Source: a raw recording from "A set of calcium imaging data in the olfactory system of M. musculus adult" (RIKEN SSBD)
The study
In vivo two-photon GCaMP imaging (variant not recorded) of the adult mouse olfactory system, covering sensory neuron cell bodies, their axon terminals in glomeruli, and mitral/tufted cells. Activity is compared during nasal airflow (natural breathing, artificial sniffing or continuous flow) and during odors at several dilutions.

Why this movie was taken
It is one recording of that collection, showing olfactory bulb mitral/tufted cells (dendrites in glomeruli, inferred) with amyl acetate 1:100000 and continuous nasal airflow in place of sniff pulses. A companion movie uses periodic airflow. Odor, dilution and airflow are inferred from file labels; the odor itself may be pulsed. Both panels show the same 509 x 24 µm strip. Top: fluorescence in gray, fixed contrast. Bottom: dF/F against the mean of 41-46 s, blurred by 4 µm: black no change, red to yellow to white increase, blue to cyan decrease. Each of 188 frames averages 3 scans, 0.106 s apart, from 41.0 to 60.8 s of a 315 s recording. Stimulus times are not recorded; the first of six odor presentations is inferred at about 48 s. Motion and bleaching are uncorrected.

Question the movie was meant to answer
Does the calcium signal in this strip change around the inferred odor time under continuous airflow and, if so, where, when and in which direction?

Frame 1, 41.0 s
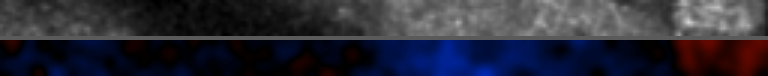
Mitral and tufted cells carry the olfactory bulb's output, and this strip probably crosses their apical dendritic tufts inside several glomeruli. Each glomerulus normally gathers axons from sensory neurons expressing one odorant receptor. Their glutamate depolarizes the tufts, calcium enters, and GCaMP brightens, while periglomerular and granule cells provide inhibition that can lower the signal. Sensory neurons also respond to the mechanical force of airflow in other work, so sniffing usually gives this input a rhythm. Continuous flow removes that pulsing, and the experiment asks whether dilute amyl acetate, expected near 48 s, still drives or suppresses these cells.

At 41.0 s the tufts are in their pre-odor state, active but not uniform. Densely labelled, mottled neuropil fills a broad central stretch and a compact, sharply bounded patch at one end, probably a separate glomerulus; a poorly labelled gap separates the central stretch from dimmer neuropil at the other end. The compact patch sits modestly above its 41–46 s mean, while the central stretch sits below its own. Neighbouring glomeruli therefore seem to fluctuate independently, probably through spontaneous or airflow-driven activity, although tissue motion could contribute. Because this frame belongs to the baseline window, neither deviation is an odor response.

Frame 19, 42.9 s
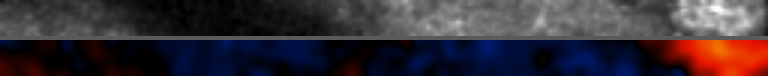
The tufts in the compact glomerulus fire a strong, synchronous calcium burst about 5 s before the inferred odor time. Their signal first falls slightly below its mean for a little over a second, returns near it by 42.6 s, then surges to about 35% above the mean across the whole patch within about 0.2 s. The same mottled dendritic pattern brightens in place, which favors calcium entry over sideways tissue motion. The preceding dip reaches about 10%, far more than the 1–2% by which this brief burst can raise the 41–46 s mean, so it could be a pause in firing, but nothing here shows that inhibition caused it.

In other work, mitral and tufted cells sharing a glomerulus are synchronized by gap junctions and glutamate spillover, and external tufted cells burst spontaneously. Such a network burst probably explains this event, although input from sensory neurons, including airflow-driven input, could trigger it. The central neuropil only drifts weakly around its mean and does not join in, supporting glomerulus-specific activity. Any later odor response here must therefore be distinguished from spontaneous bursts.

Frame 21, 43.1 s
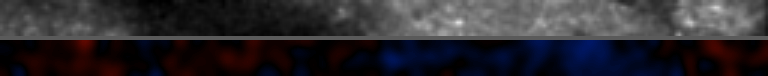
The tufts in the compact glomerulus end their burst almost as quickly as they began it. Their GCaMP signal drops across the whole patch to near its 41–46 s mean within about 0.2 s, and the mottled dendritic pattern dims in place. The shared decline suggests that synchronous firing has stopped throughout the sampled tufts. Calcium is then probably cleared by pumps, exchangers and buffers, and the fall also includes the indicator's own unbinding time. Feedback inhibition from periglomerular or granule cells may have helped end the firing, but a burst can also end intrinsically, and no clear undershoot is visible to favor inhibition.

The central neuropil only flickers weakly, so the burst neither spread there nor visibly suppressed it. The earlier motion argument needs softening: brightening in place argues against sideways shift, but a brief local focus change remains possible. This transient still precedes the inferred odor.

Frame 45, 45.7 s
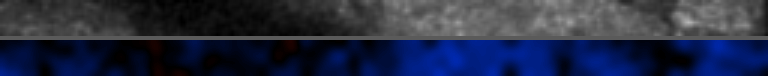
The central tufts now fluctuate too, well before the inferred odor. Their GCaMP signal rises about 13% at 43.3 s near the poorly labelled gap, more weakly around 44.0 s and again around 45.2 s, falls below its mean by 44.4 s, and is low across almost the whole stretch at 45.7 s. The compact glomerulus skips the 43.3 s rise, shares the 44.0 s rise and both falls, and brightens more than the centre at 44.8 s, so coupling is partial. This weakens my earlier claim of glomerulus-specific activity.

Shared sensory drive or brain-state input could briefly align these glomeruli, with local bursting separating them at other times. However, fine dendritic texture sharpens when the tissue brightens and blurs when it dims, so breathing- or pulse-driven focus shifts probably contribute. The dim distant neuropil brightens at 44.4 s as the others fall, which could reflect independent activity or tissue tilt.

The compact patch also drops about 7% below its mean by 43.5 s, about half a second after its burst ended. Delayed feedback inhibition or an afterhyperpolarization could cause that, but dips of this size also occur without a burst.

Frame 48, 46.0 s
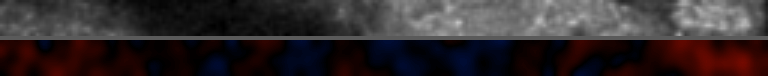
The tufts recover from the shared dip at 45.7 s in a staggered order, still before the inferred odor. The central neuropil nearest the compact glomerulus returns to its mean first, by 45.8 s, and much of the remaining centre follows by 45.9 s. The compact glomerulus stays low until then, rising modestly above its mean only at 46.0 s, as the centre settles back and the distant neuropil also brightens.

This order suggests that the centre contains more than one glomerulus, each regaining excitation on its own schedule, perhaps through local bursting or release from inhibition. Yet the lags are only one or two frames, and dendritic detail in the compact patch sharpens as it brightens, so focus change remains a strong alternative. Both ends now rise together, so a simple seesaw tilt, which I suggested earlier, cannot explain every fluctuation. The rise is weaker than the burst at 42.9 s, so it lies within the pre-odor variability.

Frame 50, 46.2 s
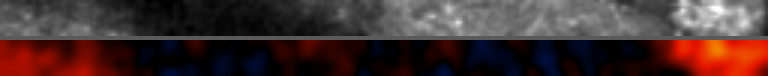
The tufts in the compact glomerulus fire a second burst, still about 2 s before the inferred odor. Their signal jumps across the whole patch within one frame, by 46.1 s, and holds through 46.2 s, so the modest rise I placed within ordinary variability at 46.0 s was probably this burst's onset. Synchronized firing of the tufts, opening voltage-gated calcium channels and perhaps NMDA receptors, would explain such a fast, patch-wide rise.

The distant neuropil brightens too, more weakly and still climbing at 46.2 s, while the centre only flickers around its mean. Spread through neighbouring tissue would not readily skip the centre; shared sensory drive or brain-state input reaching both ends is more plausible. Uniform focus change also fits poorly, although uneven movement remains possible because fine detail sharpens at both ends. Since onset time is only inferred, early odor arrival cannot be excluded, but the similar earlier burst favors ongoing activity.

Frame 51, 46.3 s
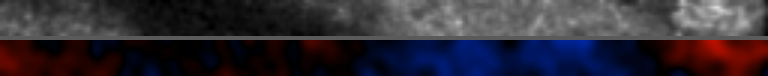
The tufts in the compact glomerulus are ending their second burst, and the central tufts drop below their mean at the same time. Within one frame the compact patch loses much of its excess signal but stays above its mean, as expected if synchronous firing has stopped and calcium is being cleared. The distant neuropil dims too, more modestly, so both ends fall together as they rose together.

The centre did not join this burst, so its drop is not burst decay. Short-axon, periglomerular or granule cells recruited by the burst could have suppressed ongoing firing there, and the timing fits lateral inhibition. However, no such central drop was clear after the burst at 42.9 s, and all three regions lose signal at once. A shared loss of drive, or a small focus shift, therefore remains at least as likely, especially since a one-frame fall is fast for GCaMP. It still precedes the inferred odor.

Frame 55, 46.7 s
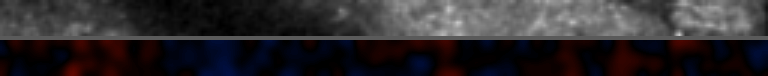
The central tufts recover from a dip that lasted about 0.4 s, while the compact glomerulus finishes its second burst. The central GCaMP signal reaches its low, about 11% below the mean, at 46.4 s, begins returning on the side nearest the compact glomerulus by 46.5 s, and is back near its mean almost throughout by 46.7 s. The compact tufts settle near their mean by 46.5 s without a clear undershoot, so strong feedback inhibition is not needed to explain the burst's end.

The central low, coming as the burst fades, could reflect brief lateral inhibition. But a similar dip at 45.7 s followed no burst, and it also recovered first beside the compact glomerulus. A recurring network rhythm or a repeated focus shift therefore fits better; beside the compact glomerulus, dendritic texture again blurs at the low and sharpens on recovery.

The distant neuropil, which lost most of its excess together with the burst, keeps only a weak remainder of 4–5% through 46.5 s, so the two ends did fall together and then relaxed at slightly different rates. Sustained odor-driven activity has not appeared.

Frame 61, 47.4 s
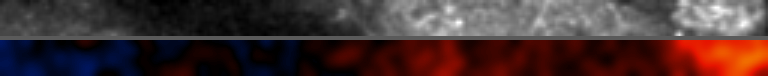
The tufts in the compact glomerulus launch a third burst, about 0.6 s before the inferred odor. Their GCaMP signal dips below its mean at 47.0 s and recovers by 47.1 s. By 47.2 s it rises toward the outer end, and by 47.4 s strongly across the whole patch. Tuft-to-tuft recruitment through gap junctions and glutamate spillover could explain this spread, though it takes only one frame.

A dip also preceded the first burst. External tufted cells can rebound from hyperpolarization through Ih and T-type calcium channels in other work, but the centre and distant neuropil dip at 47.0 s as well and dendritic detail blurs, so focus shift may explain that low.

The centre now rises modestly with the burst while the distant neuropil stays below its mean, reversing the 46.2 s pattern and weakening my idea of drive shared by the two ends. Bursts near 42.9, 46.2 and 47.4 s suggest irregular ongoing activity, but with odor timing only inferred, this one could be an early response; persistence or repetition would help decide.

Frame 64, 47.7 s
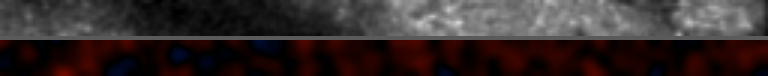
The tufts in the compact glomerulus end their third burst without turning it into a sustained response. Their GCaMP signal fades over three frames, from strong at 47.4 s through intermediate at 47.5 and 47.6 s to just above its mean at 47.7 s. The mottled dendritic pattern stays recognizable as it dims, so falling calcium after synchronized firing explains this better than a focus shift. The graded decline probably combines calcium clearance, indicator unbinding and perhaps a few tufts still firing. The absence of an undershoot gives no sign of lasting feedback inhibition.

The central tufts lose their modest rise sooner, and the side facing the compact glomerulus shows only weak, patchy dips at 47.6 s, too small to establish lateral inhibition. The distant neuropil climbs slightly above its mean as the burst fades, so the regions again follow different time courses. This brevity favors ongoing bursting over an early odor response, though a transient response remains possible.

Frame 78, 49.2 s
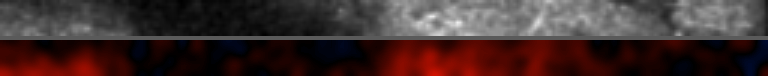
The central tufts and the distant neuropil switch on together about 1.2 s after the inferred odor onset, while the compact glomerulus, the main burster so far, stays near its mean. It follows a second and a half of weak fluctuation, including a shared dip of centre and compact patch at 48.6–48.7 s. The centre is still slightly below its mean at 49.1 s, and one frame later it is about 13% above it near the poorly labelled gap, with the increase fading toward the compact glomerulus; the distant neuropil gains about as much.

Amyl acetate probably excites sensory neurons feeding some of these glomeruli but not the compact one, whose receptor may be insensitive at this dilution. By size alone the case is not made, because the centre rose as much at 43.3 s, before the inferred odor. What is new is that the centre and the distant neuropil rise together without the compact patch, and that a fine dendrite-like process in the centre brightens with them. A focus shift may add to the signal; growth, persistence or repetition must decide.

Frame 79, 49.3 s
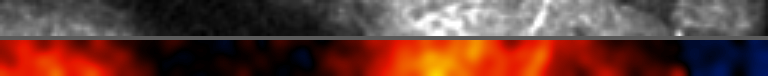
The central tufts and the distant neuropil intensify their activation within one frame, making the odor-response reading much stronger. Their GCaMP excess roughly triples or more, to nearly 50% in the central part nearest the poorly labelled gap and about 25% in the distant neuropil, well beyond any pre-odor fluctuation in either, and stays near 12% beside the compact glomerulus. Sensory neurons responding to amyl acetate probably release glutamate there, recruiting tufts that then reinforce one another through gap junctions and spillover. The activation steps down just past the fine dendrite-like process, which itself lights up as strongly as the most active neuropil; this suggests calcium entry along an individual dendrite and perhaps a border between glomeruli. A small bright structure at the near edge of the compact glomerulus also begins to brighten, so it probably belongs to the odor-activated tufts and not to the patch it touches.

The compact glomerulus now drops slightly below its mean across most of the patch, by about 4%. Short-axon and periglomerular cells driven by the active glomeruli could be inhibiting its tufts, since short-axon cells extend processes to many glomeruli and release GABA (PMC7304284). But so small a dip lies well within its pre-odor range. Uniform focus change would not easily produce opposite signs, but tilt could, so suppression needs persistence or repetition.

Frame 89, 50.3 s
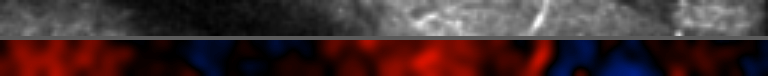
The activated tufts sustain their candidate odor response for about a second in two waves, then lose most of it by 50.3 s. The centre peaks about 64% above its mean at 49.5 s, sags to 28% at 49.8 s, regains 60% at 50.0 s and is down to 15% by 50.3 s. The distant neuropil peaks at 58% at 49.5 s but recovers only to 31%, which suggests glomeruli with different sensory drive or adaptation. The dendrite-like process and the small bright structure bordering the compact glomerulus follow the same two waves, placing both with the odor-activated tufts. A rhythm in odor delivery or sensory drive, or recurrent excitation checked by inhibition, could make the waves, which are about half a second apart although the airflow is continuous. In a companion recording of the same strip with periodic airflow, the same regions rise strongly in two waves from 48.6 s while the compact glomerulus stays out, which supports odor drive over a chance fluctuation.

The compact tufts stay mostly 2–10% below their mean until 50.0 s, lowest at 49.9 s, then rise briefly to 14% above it at 50.2 s as the others fade, and settle near it at 50.3 s. Odor-recruited lateral inhibition with a small rebound would fit; in other work, short-axon cell GABA followed by dopamine-enhanced Ih gives external tufted cells such a rebound (PMC7304284). But the low is no deeper than pre-odor lows, and the neighbouring central tufts drop as the patch rises, so tilt remains possible. Fine detail in the centre nearest the gap stays sharp at 50.3 s, so loss of focus does not explain the decline there.

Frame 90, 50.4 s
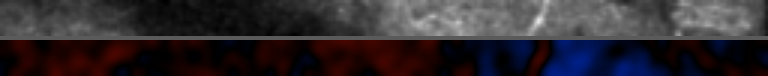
The activated tufts lose most of their remaining odor-candidate response within one frame, leaving only a weak GCaMP excess of about 4% in the distant neuropil and in the centre nearest the poorly labelled gap. This is the tail of a decline already under way, in which the central excess has more than halved in each of the last two frames, so sensory drive is probably waning through adaptation, inhibition or the end of an odor pulse while calcium is cleared. That is quick for many GCaMP variants, and central detail softens now, so a focus shift may speed the last step.

The central tufts beside the compact glomerulus fall further below their mean, to about 7%, and the low now extends past the dendrite-like process. They were only weakly activated, so decay of their own response cannot explain this; delayed lateral inhibition could. Yet earlier dips reversed within about 0.4 s, so only persistence would support suppression. The compact glomerulus stays near its mean, arguing against a uniform focus change but not tilt. The process keeps only a small excess, so its decay follows that of the surrounding tufts.

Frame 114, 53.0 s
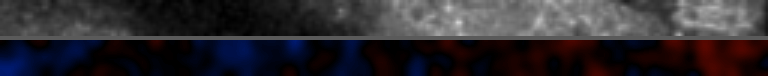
The compact glomerulus's tufts enter a spell of repeated lows as the candidate odor response ends. Their GCaMP signal sits 6–13% below its mean from 50.6 to 51.7 s, returns near it around 51.9 s, drops again to 14% below at 52.6 s, and then rises to 11% above at 52.9 s, fading to 6% by 53.0 s. Lasting inhibition from periglomerular or short-axon cells would not readily allow the return at 51.9 s, so intermittent inhibition or reduced firing between bursts fits better. These are the deepest lows so far by only a little, and a focus shift may contribute: at 51.0–51.2 s the centre dips as well. At 52.6 s the centre rises weakly near the poorly labelled gap while the compact patch is at its lowest, so uniform focus change cannot explain that one.

The 52.9 s rise is shared by the centre, the dendrite-like process and the compact patch, and it lasts a frame or two, so shared drive or a brief movement explains it better than a burst in one glomerulus.

The distant tufts are back at their mean by 50.5 s, together with the centre. They brighten by 5–7% at 50.8–50.9 s, no more than they did before the inferred odor, then fall slightly below their mean by 51.7 s, so this is weak evidence for a longer response there. The central low beside the compact glomerulus reverses by 50.8 s, weakening the case for delayed lateral inhibition.

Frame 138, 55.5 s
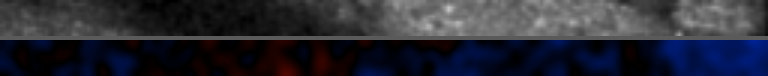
The compact glomerulus's tufts fire a brief, patch-wide burst at 54.1 s, about half the size of their bursts before the inferred odor, while the other tufts show only weak activity and no second odor-like response. The compact signal is near its mean by 53.8 s, jumps to 17% above it within one frame at 54.1 s, is already halved at 54.2 s and falls to about 10% below by 54.7 s. It is briefly above its mean at 54.9 s, is about 5% below at 55.1 s and is low again by 55.5 s. Synchronized tuft firing explains so local an event best, because the centre stays slightly below its mean throughout it.

The centre is lowest near the poorly labelled gap at 53.3 s and again at 54.9 s, and rises by up to 7% at 54.5 s while the compact patch is falling, so these regions do not simply move together. The compact low comes several seconds after the candidate response and follows a burst, which weakens my suggestion that odor-recruited inhibition holds these tufts down; an afterhyperpolarization or local feedback inhibition is as likely. Bleaching cannot be the main cause, given the burst and the steady signal elsewhere, but tilt may contribute when centre and patch move oppositely. The gap's brief rise at 53.6–53.8 s is weak evidence of activity, because few labelled processes resolve there and it flickered as much at 43.6 s.

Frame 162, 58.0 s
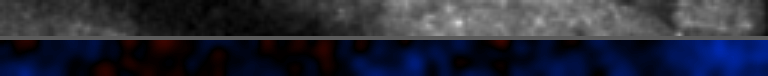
The tufts remain in weak, uncoordinated activity, with no second odor-like response and no patch-wide burst. The compact glomerulus hovers at or a few percent below its mean, with brief positive flickers of 6–9% at 55.7 and 57.5 s, then falls about 11% below it across the whole patch at 58.0 s. Sparse, unsynchronized firing could produce this. Its repeated recoveries argue against steady inhibition or bleaching as the sole cause of its lows.

The central tufts rise modestly almost throughout at 57.2 s, then drop by 57.6 s, most deeply toward the poorly labelled gap, and largely recover by 58.0 s. Inhibition could contribute, and the compact patch's flicker at 57.5 s coincides with the central fall, but the bright dendritic spots blur at the low and return afterward while the compact patch stays sharp, so local movement or tilt is more likely. This low reaches about 13%, comparable to pre-odor dips, which shows how much central signal can change without any sign of odor.

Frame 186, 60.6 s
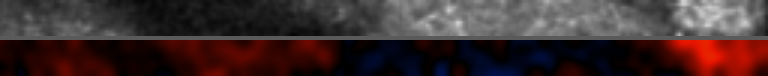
The compact glomerulus's tufts fire two more bursts, at 59.7 and 60.6 s, about half the size of those before the inferred odor and similar to the one at 54.1 s. Their GCaMP signal recovers from a low of about 14% below the mean at 58.4 s to slightly above it by 58.6 s, dips again near 59.2 s, rises 16% above at 59.7 s, falls 10% below at 60.1–60.2 s and surges to 21% above at 60.6 s. Bursting has therefore continued intermittently, which argues against damage, bleaching or steady inhibition as the cause of the lows between. Renewed external tufted cell bursting could explain it, and each burst follows a dip, as rebound firing would predict, though dendritic detail dims at the 60.1 s low and returns at the peaks, so focus shift may add.

The distant neuropil rises by 8% around the first peak, starting a frame earlier, and by only about 4% at the second, while the centre is nearly unchanged at 59.7 s, apart from a later rise beside the compact glomerulus, and at 60.6 s. That revives the idea of drive shared by the two ends, which I had weakened at 47.4 s, but only faintly. The poorly labelled gap brightens at 60.4–60.6 s; its cause is unclear, because few labelled processes resolve there.

The two-wave rise between 49.2 and 50.3 s in the centre and distant neuropil remains the only odor candidate in this clip, which holds no repeat to confirm it.

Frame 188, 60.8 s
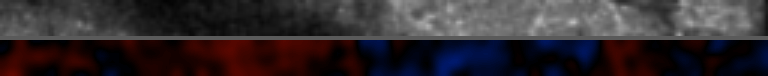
The tufts in the compact glomerulus end their renewed burst within about 0.2 s, showing that the resumed activity is again brief. Their GCaMP excess falls from strong at 60.6 s to weak at 60.7 s and near the mean at 60.8 s, while the mottled dendritic pattern dims in place, much as it did after the 42.9 s burst. Synchronized firing has probably stopped and calcium is being cleared, although a small focus shift could speed the apparent fall. No clear patch-wide undershoot points to strong feedback inhibition.

Parts of the centre dip slightly below their mean as the burst fades, but the central tufts closest to the compact glomerulus are modestly raised, which argues against simple lateral inhibition from it. The fine dendrite-like process is sharp there, so local movement may contribute. The distant neuropil keeps a weak, patchy elevation rather than falling with the burst, so the drive shared by the two ends that I revived at 60.6 s again looks doubtful.

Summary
Mitral and tufted cells receive glutamate from sensory axons within glomeruli, while periglomerular, short-axon and granule cells can inhibit them; GCaMP reports the resulting calcium. This strip probably crosses tufts of several glomeruli, though their identity is inferred. Before the inferred odor, the compact glomerulus fired brief, patch-wide bursts near 42.9, 46.2 and 47.4 s, each about 35–40% above its mean, probably reflecting synchronized tuft activity. The centre and distant neuropil fluctuated more weakly, sometimes in step with it and sometimes not. From 49.2 s the centre and distant neuropil rose strongly together, to about 60% above their means at 49.5 s, sagged at 49.8–49.9 s, rose again at 50.0–50.1 s and were back near their means by 50.5 s. A dendrite-like process and a small structure bordering the compact glomerulus followed them. The compact glomerulus was mostly 2–10% below its mean from 49.3 to 50.0 s and rose briefly at 50.2 s. Afterwards activity was weak and uncoordinated, except that the compact glomerulus fired smaller bursts at 54.1, 59.7 and 60.6 s between repeated lows. Focus shifts probably shaped some shared dips.

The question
Yes for the calcium change, not proven for its cause. After the inferred odor time the centre, most strongly near the poorly labelled gap, and the distant neuropil rise from 49.2 to 50.3 s, starting about 1.2 s after 48 s. Their peaks are about five times their largest pre-odor rises, and no lateral shift or loss of detail accompanies the rise. The compact glomerulus does not join in; its small dip lies within its pre-odor range. A companion recording of the same strip with periodic airflow shows the same pattern, from about 48.6 s and stronger, which makes odor drive likely. Stimulus times are still unrecorded, focus changes are uncorrected, and this clip contains one inferred presentation. The compact glomerulus's later bursts resemble its earlier ones, so they need not be odor responses.

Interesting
1. The compact glomerulus bursts before the inferred odor, shows no such burst from 47.6 s to 54.1 s, then bursts again at about half the size. External tufted cells may drive it, with odor perhaps damping or resetting their rhythm. I am fairly confident of the bursts, much less that the odor changed them. Blank trials, silencing sensory input and blocking gap junctions would test this.

2. Under continuous airflow the response still comes in two waves about half a second apart, close to the 0.6 s spacing seen with periodic airflow in the companion recording. A rhythm in odor delivery or in the bulb's own circuits could cause this. My confidence is moderate for the waves and low for the cause. Recording the odor and flow at the nose, and averaging all six presentations, would help.

3. The centre's response is graded, stepping down just past the dendrite-like process, and the distant neuropil's second wave is weaker than its first, suggesting glomeruli with different sensitivity or adaptation. The compact glomerulus is slightly low meanwhile, which could mean lateral inhibition, but similar lows occur outside the response. My confidence is moderate for the gradient and low for the mechanisms. Mapping glomerular borders, imaging sensory terminals, varying concentration and silencing short-axon or periglomerular cells could separate sensory input from local processing.

